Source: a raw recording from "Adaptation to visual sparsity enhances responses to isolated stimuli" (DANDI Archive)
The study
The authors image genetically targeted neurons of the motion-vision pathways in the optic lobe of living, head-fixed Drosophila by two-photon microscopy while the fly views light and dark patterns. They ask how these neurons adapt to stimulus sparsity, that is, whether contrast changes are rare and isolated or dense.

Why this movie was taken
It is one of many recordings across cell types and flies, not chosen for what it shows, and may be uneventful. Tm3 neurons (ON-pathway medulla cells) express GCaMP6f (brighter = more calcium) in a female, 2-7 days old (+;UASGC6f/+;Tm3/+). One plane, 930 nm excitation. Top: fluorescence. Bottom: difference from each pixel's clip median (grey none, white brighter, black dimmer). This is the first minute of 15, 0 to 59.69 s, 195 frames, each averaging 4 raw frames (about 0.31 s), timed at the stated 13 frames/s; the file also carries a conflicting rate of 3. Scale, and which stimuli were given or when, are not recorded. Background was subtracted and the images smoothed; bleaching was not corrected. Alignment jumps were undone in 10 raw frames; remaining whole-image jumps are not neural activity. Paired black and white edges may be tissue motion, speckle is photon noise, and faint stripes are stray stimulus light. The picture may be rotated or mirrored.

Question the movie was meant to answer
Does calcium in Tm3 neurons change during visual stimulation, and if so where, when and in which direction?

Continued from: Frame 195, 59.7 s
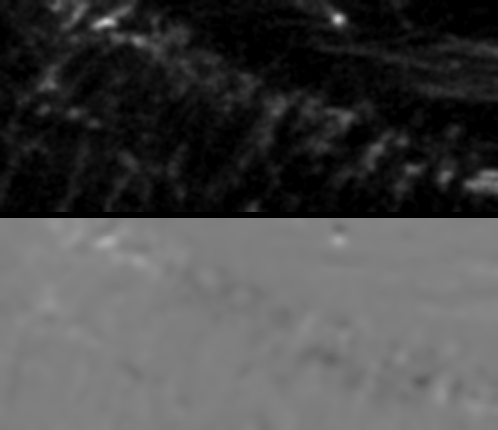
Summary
Tm3 neurons relay brightness increments from the outer medulla to T4 dendrites and the lobula. In other work, light reverses sign between L1 and Tm3 through glutamatergic and GABAergic inhibition (PMC6845231); Tm3 depolarizes and calcium enters its processes.

The main event is a field-wide rise at the start. Mean fluorescence began near its later baseline, reached 2.4 times that by 0.6 s and about four times at 4.3 s, and returned by about 14 s. Thin neurites and the fibre bundle took part, the bundle rising fourfold within about a second and clearing last. On top of this, arbors rose in column-sized patches: bundle-side columns at 4.3 s, and arbors nearer the bundle from 5.5 to 8.3 s. Later transients were local, about twofold, and mostly cleared within a second or two: the spindle at 25.5 s, bundle-side columns at 27.7, 51.1 and 52.6 s, extreme-end boutons at 31.4 s, and the network with the mid-band column at 32.0 s.

The tissue also moved. The plane at 59.7 s resembles that at 0.0 s, drifted away between about 4 and 11 s, and returned between about 30 and 34 s. That drift is too slow to make the brief transients. A few frames (22.2, 22.5, 25.8 and 26.5 s) seem partly filled with the clip average.

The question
The movie answers this partly. Calcium does change in Tm3, mainly upward: once across the whole field (0.3 to about 14 s), then locally at mid-band, the bundle side and the network beyond. The initial rise is not focus, since the pattern is kept, and not uniform gain, since some boutons barely rise as fibres double. Nor is the decline bleaching, since the signal began equally low. Falls below median, as at 59.7 s, may reflect depth and do not show active inhibition.

Whether vision caused any of it is not shown. In two other first-minute recordings, of Tm3 and of Mi1 in other flies, the arbors flash together from about 4.3 s, repeatedly some 2 s apart, at nearly the same times in both flies, which suggests a shared stimulus program. The signal here does not follow that sequence overall; only the surges at 4.3 and 27.7 s coincide. This fly may have had another program, or columns that responded poorly to it, so adaptation to sparsity cannot be judged.

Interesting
1. The long processes shared the opening rise and lost it slowly: the bundle was still near three times its median at 11 s, when many arbors were near theirs. Slow extrusion in axons after a strong shared depolarization, or a change in the fly's state, could explain it. I am fairly sure the rise is calcium, unsure of its cause; the other Tm3 fly showed none. Delaying the stimulus after scanning starts, recording in darkness and tracking the fly's movement would separate these.

2. Neighbouring columns often rose at different times (5.8, 20 to 21, 27.7 to 28.6 and 51 to 53 s). This could reflect retinotopic input or independent spontaneous activity. I am fairly confident they differ, less sure why. Mapping receptive fields and recording in darkness would test this.

3. The surge at 4.3 s and the transient at 27.7 s fall when the other flies' arbors rise. They could be true visual responses in a few columns, or chance; my confidence is low. Stimulus timestamps and repeated trials from the rest of the recording would tell.

